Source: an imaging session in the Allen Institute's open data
# A chorus and a pause in motor cortex, around a neuron that did not learn

For twenty minutes, one neuron in a mouse's motor cortex controlled the animal's access to water. The neuron seemed indifferent to the job. It burst no more often than it had at rest, and its resting activity would have earned at least as many rewards.

Other cells in the same patch of cortex were far from indifferent. Half of those recorded were active almost all the time, unlike typical excitatory cells of the upper layers, and they followed the task closely. Five rose and fell nearly as one. Seven others dimmed for a second or two when the mouse drank, and six of them did the same when she apparently moved without any water. Two still reflected the last trial's outcome well into the next. These continuously active cells behave like inhibitory interneurons, although nothing in the recording proves that identity.

## The circuit and the task

Layer 2/3 of motor cortex contains a majority of excitatory pyramidal cells, which mostly fire sparsely, and a minority of inhibitory cells, many of which fire all the time. The inhibitory cells fall into families named for the markers parvalbumin, somatostatin and VIP. VIP cells mainly inhibit other inhibitory cells, so a rise in one family can mean a fall in another.

Here 32 hand-picked cells were imaged 170 µm deep in the primary motor cortex of a nine-month-old female mouse. Their fluorescence reports calcium, a slow stand-in for spiking. The mouse carried the indicator XCaMP-G under the control of a glutamatergic driver, Slc17a6-Cre, which suggests an excitatory sample. Seven months earlier, however, she had also been injected with a virus carrying jGCaMP8s under a promoter active in neurons generally. Both indicators are green, so if the virus reached this patch, inhibitory cells would have been visible too.

Three minutes of rest preceded 118 trials. Each trial began with the water spout out of reach and a tone. Whenever one chosen cell, the conditioned neuron, brightened above its resting level, the spout stepped closer, after a measured delay of 0.47 s. Thirteen steps within ten seconds brought it into place, and the next lick released water. After a reward, the next trial waited until the neuron had fallen quiet. After 21 trials the experimenter made the task harder, so that the same fluorescence moved the spout less than half as fast.

The field of view was new, but the mouse acted as if she knew the routine. On half of the rewarded trials she was already licking at the spout as it approached. She typically licked 0.11 s after it arrived, then kept licking for about 1.8 s. In published work on this task, the conditioned neuron's activity roughly doubles within 40 trials on average, while most of its neighbours change little (Daie and colleagues, 2026, preprint).

## Half the cells are seldom quiet

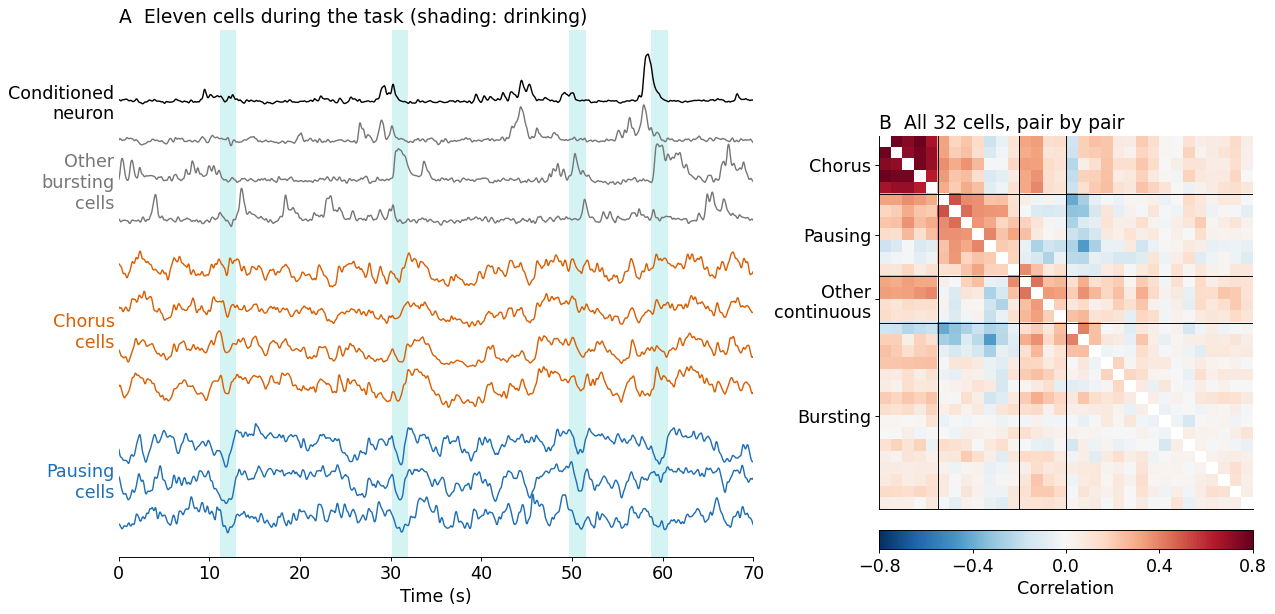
Sixteen cells, including the conditioned neuron, sat at a low baseline interrupted by discrete events. The typical one spent 6% of the session in the upper half of its own brightness range. Four of these bursting cells were nearly silent, and so give a useful measure of the background glow from surrounding axons and dendrites.

The other sixteen fluctuated continuously, typically spending 36% of the time in the upper half of their range. Two spent 65% of the time there, so that their conspicuous events were downward dips from a high plateau. The two styles grade into each other, but they are stable traits: 30 of the 32 cells fell on the same side of the divide at rest.

Task signals were more common among the continuous cells. With background glow discounted, all 16 changed around reward more than they did at random times, against 7 of the 16 bursting cells, a count that includes the four near-silent ones in its total. Eight responded within half a second of the start of a trial, against two bursting cells. The continuous cells were also typically 13% brighter during the task than at rest, while the typical bursting cell was unchanged.

Part of this contrast is a matter of visibility, since a cell that is already firing can show a decrease and a silent one cannot. My best guess at the biology is that many of the continuous cells are interneurons. Parvalbumin and VIP cells in layer 2/3 of sensory cortex fire at high rates even without stimulation (Sachidhanandam and colleagues, 2016). The even split says nothing about cortex at large, because cells that are always lit are easy for an experimenter to pick.

## Five cells act as a chorus

Four continuous cells were correlated with one another at 0.71 to 0.78. A fifth, visible for two-thirds of the session, joined them at 0.63 to 0.70. No other pair exceeded about 0.5, and the typical pair of bursting cells reached only 0.03. The chorus numbers below refer to the four fully recorded members.

The task did not create this group. Its average correlation was 0.73 at rest and 0.76 during the task. It was still 0.69 after discounting everything predictable from tones, rewards, measured brain movement and background glow. The members had independent photon noise, so they were not one patch of tissue measured repeatedly. They also differed in detail: one peaked as the reward arrived, while three peaked about two seconds later.

The wider pattern of partnerships was largely present beforehand too. Across all 496 pairs, correlations at rest predicted correlations in the task with a coefficient of 0.73.

Such tight agreement suggests cells of one type that share a strong input, perhaps reinforced by electrical coupling. In visual cortex, parvalbumin cells, VIP cells and one subset of somatostatin cells are each strongly synchronised with their own kind, whereas few pyramidal pairs are (Knoblich and colleagues, 2019). The positions of the present cells were not available, so whether the chorus is a tight cluster or a scattered network is unknown.

## The conditioned neuron earned rewards without learning

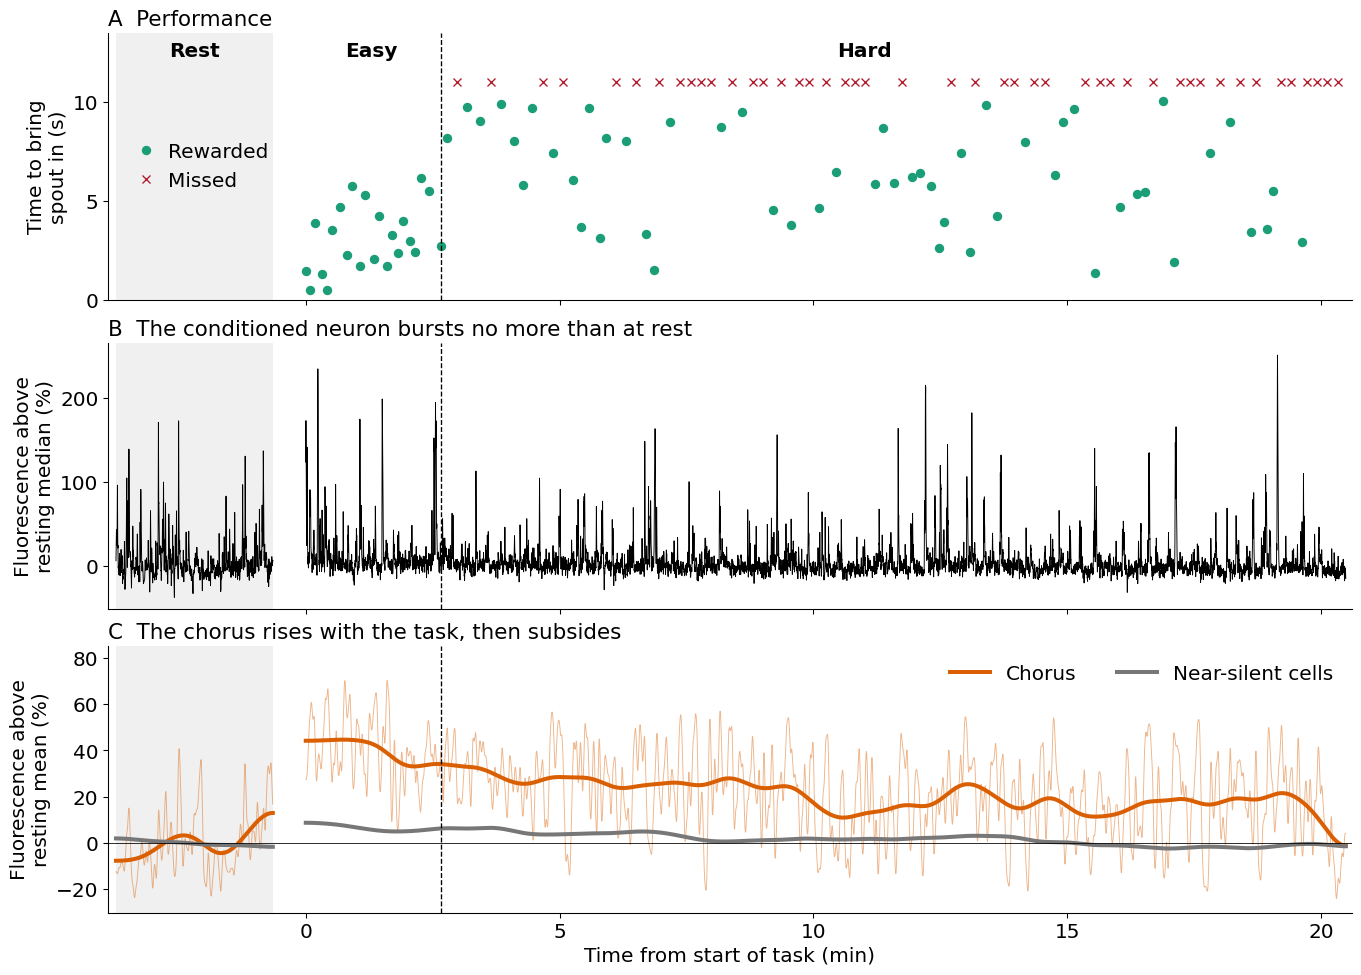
The mouse succeeded on all 21 easy trials, in a median of 3.0 s. On the hard setting she succeeded on 52 of 97. Across successive thirds of the hard period her success rate was 63%, 53% and 45%, a downward drift too small to be sure of.

The conditioned neuron's bursts, counted as rises of at least 30% above baseline, came 10.4 times a minute at rest and 8.6 times a minute in the easy trials. Across the three hard periods they came 5.9, 6.8 and 6.1 times a minute. The cell may have been chosen during an unusually lively spell, so the fall from rest should not be read as suppression. There was no sustained rise, and the cell did not respond to the tone.

Nor was there any sign that it timed its bursts to the trials. The rule that converts its fluorescence into spout movement reproduces 95% of the real outcomes on the hard setting. Given the same activity shifted to arbitrary times, that rule yields 55% successes, essentially what the mouse achieved. Given the resting activity, it yields 60 to 70% on the hard setting and 97% on the easy one. The perfect start therefore required no skill.

One observation does point towards learning. Successful hard trials became quicker, from 8.1 to 5.4 s, although the trend was marginal. Fading offers a simpler account. The cell's baseline dimmed by about 3%, and the spout's slow creep between bursts fell from 0.88 to 0.55 steps per second. Slow successes would then turn into misses, leaving the quick ones.

That creep also blurred the feedback. The threshold sat at the cell's median brightness, so noise and small fluctuations were enough to move the spout. On the hard setting, 52% of steps followed no clear burst, and even failed trials averaged 8 of the 13 steps needed. Feedback this diluted may have given the circuit little to learn from. It cannot be the whole explanation, because the mice in the published study learned with a threshold at the median and a similar half-second delay.

## Its bursts belong to wider events

The conditioned neuron had no close partner in the task, and its strongest correlation with any cell was 0.24. Yet it did not burst alone. Across 88 bursts that arose from quiet, nine other cells rose by 5 to 12% within the first 0.45 s, while the background rose by 2% or less. Seven of the nine were continuous cells, including three members of the chorus.

This is too early to be a response to the spout movement that the burst caused. It does not depend on reward either, because the same cells rose by 4 to 11% during the 44 bursts that no water followed. No recorded cell reliably announced a burst 0.2 to 0.7 s ahead.

The probable mechanism is a shared surge of input, perhaps accompanying a small body movement. Continuously firing cells would register such surges readily, while the conditioned neuron would burst on only some of them. If so, the mouse was being rewarded for a network event of which this one cell was an unreliable reporter.

## The chorus rises with the task and slowly lets go

While the conditioned neuron's average brightness stayed within 8% of its resting value, the chorus changed greatly. It was 40% above rest during the easy trials, then 28%, 18% and 16% above rest across the three hard periods. The near-silent cells went from 6% above rest to 1% below, so general fading could explain up to two-fifths of the decline.

Fewer rewards do not fully explain it either. In the stretches between rewards, the chorus still fell from 27% above rest to 11%.

The decline was greater in the troughs than in the peaks. In the easy trials the chorus seldom dropped below 13% above its resting mean. By the last third it regularly sank to 18% below that mean, while its peaks had slipped from about 70% above to 50%. As these shared swings widened, the correlation among its members rose from 0.65 to 0.80.

This looks like an animal that starts out continuously alert and later alternates between engagement and lapses. Arousal signals such as acetylcholine could produce it, as could a change in how much she fidgeted. Pupil size and body movement were not available to decide. The chorus did rise when the brain shifted slightly under the microscope, with correlations of about 0.3 to 0.4, which fits a link to movement.

## Seven cells pause during drinking, and six also pause without water

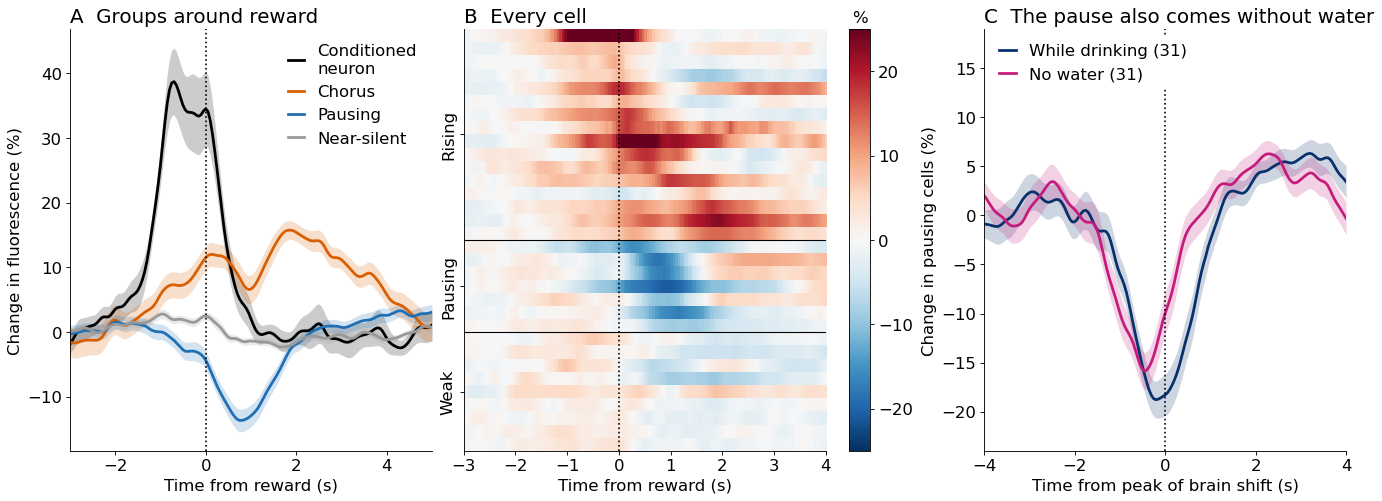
Activity around reward unfolded over nearly three seconds, and most of the cells that rose were already brightening before the water came. The conditioned neuron peaked first, 39% above baseline and 0.7 s before the water, as the design of the task dictates. Seven cells peaked within about 0.2 s of the rewarded lick. Four bursting cells followed between 0.35 and 1.0 s, and another at 1.6 s. Three chorus cells came last, at 1.8 to 2.0 s, about when licking ended. The average order of these 16 cells was reproducible between alternate trials, with a rank correlation of 0.94, although single trials followed it only loosely.

Seven continuous cells went the other way. During drinking they dimmed by 8 to 20%, averaging 12%, which took them a third to a half of the way to their dimmest levels. The group dipped on 61 of 72 rewards. Two began to fall before the water arrived. The other five were halfway down 0.2 to 0.5 s after it. Their lowest points ranged from 0.3 to 1.4 s. When a trial simply timed out, the group did not dip. Longer licking did not prolong the pause: the cells had half recovered at 2.0 s with bouts of about 1.4 s, and at 1.35 s with bouts of about 2.1 s.

The pause went with movement. The brain shifted during drinking, by roughly a twentieth of the width of a cell's outline. The pause was 18% on the third of rewards with the most displacement and 7% on the third with the least. As the shifts grew over the session, it deepened from 4% in the easy trials to between 13 and 19% in the hard ones.

Water was not needed. In the last 13 minutes the brain made 31 similar shifts well away from any reward, presumably when the mouse moved. The pausing cells dimmed by 13% during these, against 16% during as many shifts that accompanied drinking. Six of the seven took part, and only one paused for drinking alone. The pattern of rises and falls across the other recorded cells and these seven together was much the same in both cases, with a correlation of 0.84. The chorus's response to reward may also reflect movement, since displacement predicts all of its rise during drinking and half of its late peak.

Cells can dim merely by slipping out of place, and with brain position measured only once a second, some of that cannot be excluded. But the shifts were small, and the near-silent cells dimmed by only 1 to 2% at reward. Similar shifts also had different effects on the brightest cell, which was unchanged during drinking and rose by 19% without water. The pause is probably a neural accompaniment of movement, of which drinking is one kind.

Reward is known to activate most VIP interneurons across the cortex (Szadai and colleagues, 2022). Movement recruits them too, and they inhibit other interneurons. One guess is that the pausing cells are such targets, and that their dip releases the bursting cells that peak in the same second. The chorus is an imperfect candidate for the source of that inhibition. It sagged between its two peaks during the pause, and from moment to moment it was positively correlated with the four most closely linked pausing cells, at about 0.2 to 0.3.

## An opposed pair reflects the last outcome during the next trial

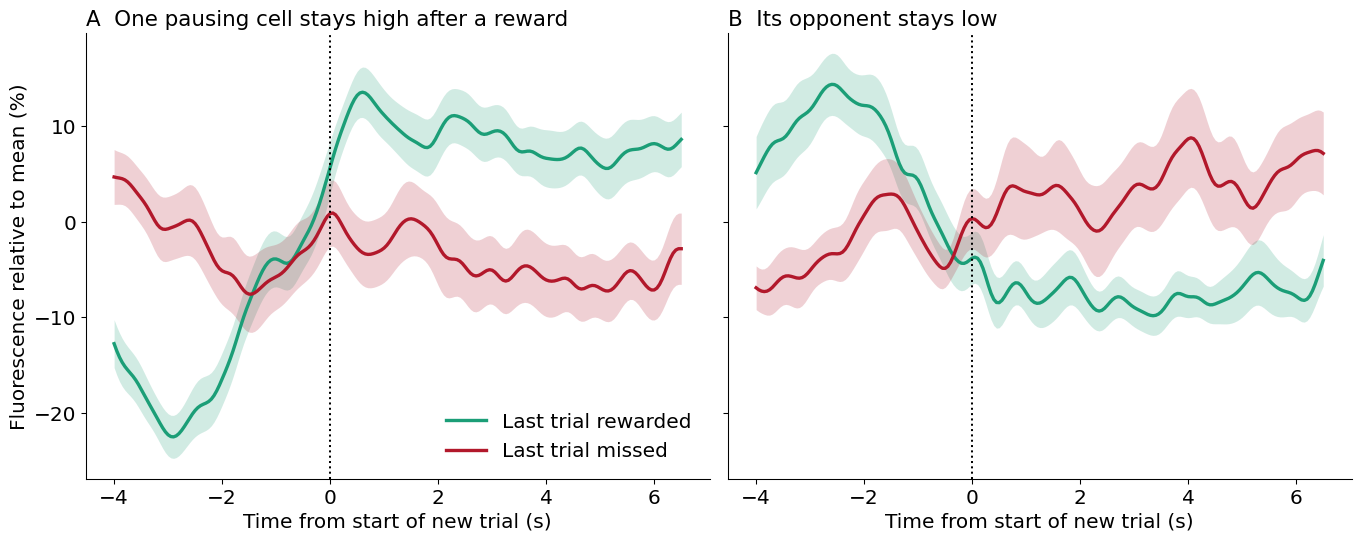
The clearest opponents of the pausing cells lay outside the chorus. The deepest-pausing cell and one bursting cell moved in opposite directions throughout the task, with a correlation of −0.46. During drinking, the first fell by 20% and the second rose by 14%. They parted in the same way during the shifts without water, falling by 24% and rising by 28%.

As the next trial began, about 3.6 s after the water, they swapped. Over the following six seconds, the pausing cell was 13% brighter if the last trial had been rewarded than if it had failed, and its opponent was 11% dimmer. A third cell was 7% dimmer, and the conditioned neuron 3%. These differences come from 66 long trials, and each appeared in both halves of the hard period. In the pair they lasted until at least ten seconds after the reward. Drift does not explain them, and neither does lingering calcium, because the pair had reversed sign.

Early in a trial, the continuous cells together revealed the previous outcome on 71% of held-out trials, where guessing would give about 54%. The bursting cells managed 64%. The continuous cells could not predict the coming outcome, scoring 53%. The mouse herself succeeded on 44% of trials after a reward and 64% after a miss, a suggestive difference that falls short of significance (p = 0.07).

This trace of the past need not be a dedicated memory. The brain itself sat slightly differently after rewards and misses, and allowing for that shrank the pair's differences to 8% and 7%. The simplest guess is a mouse that settles after drinking and grows restless after failing. A slow rebound between two mutually inhibitory populations could also contribute.

Two cells were unusual in other ways. The deepest-pausing cell followed the chorus at rest, with a correlation of 0.44, and abandoned it in the task, at −0.11, the largest such change in any cell. The link stayed absent in every three-minute stretch and between rewards, as though a different input had taken the cell over. The brightest cell of all, 2.5 times as bright as the typical one, opposed the two plateau-like pausing cells at −0.3 to −0.4, both at rest and in the task. Since it rose during the waterless pauses but not during drinking, it may distinguish two kinds of movement that those cells treat alike.

## What this session adds

This is one session in one mouse, with cells chosen by hand and no marker of their type. It shows that a respectable success rate in a single-neuron task can arise from activity the neuron already had. It also shows that the surrounding cortex can change with the task's start, its rewards and its recent history while the rewarded cell gains nothing. Much of what looked like a response to reward recurred without water, and probably reflects how the mouse moved. These signals were most common among continuously active cells, whose partnerships largely existed before the first trial. That these cells are distinct families of interneurons, with the pause opening a brief window of reduced inhibition, remains a hypothesis that labelling them would test.

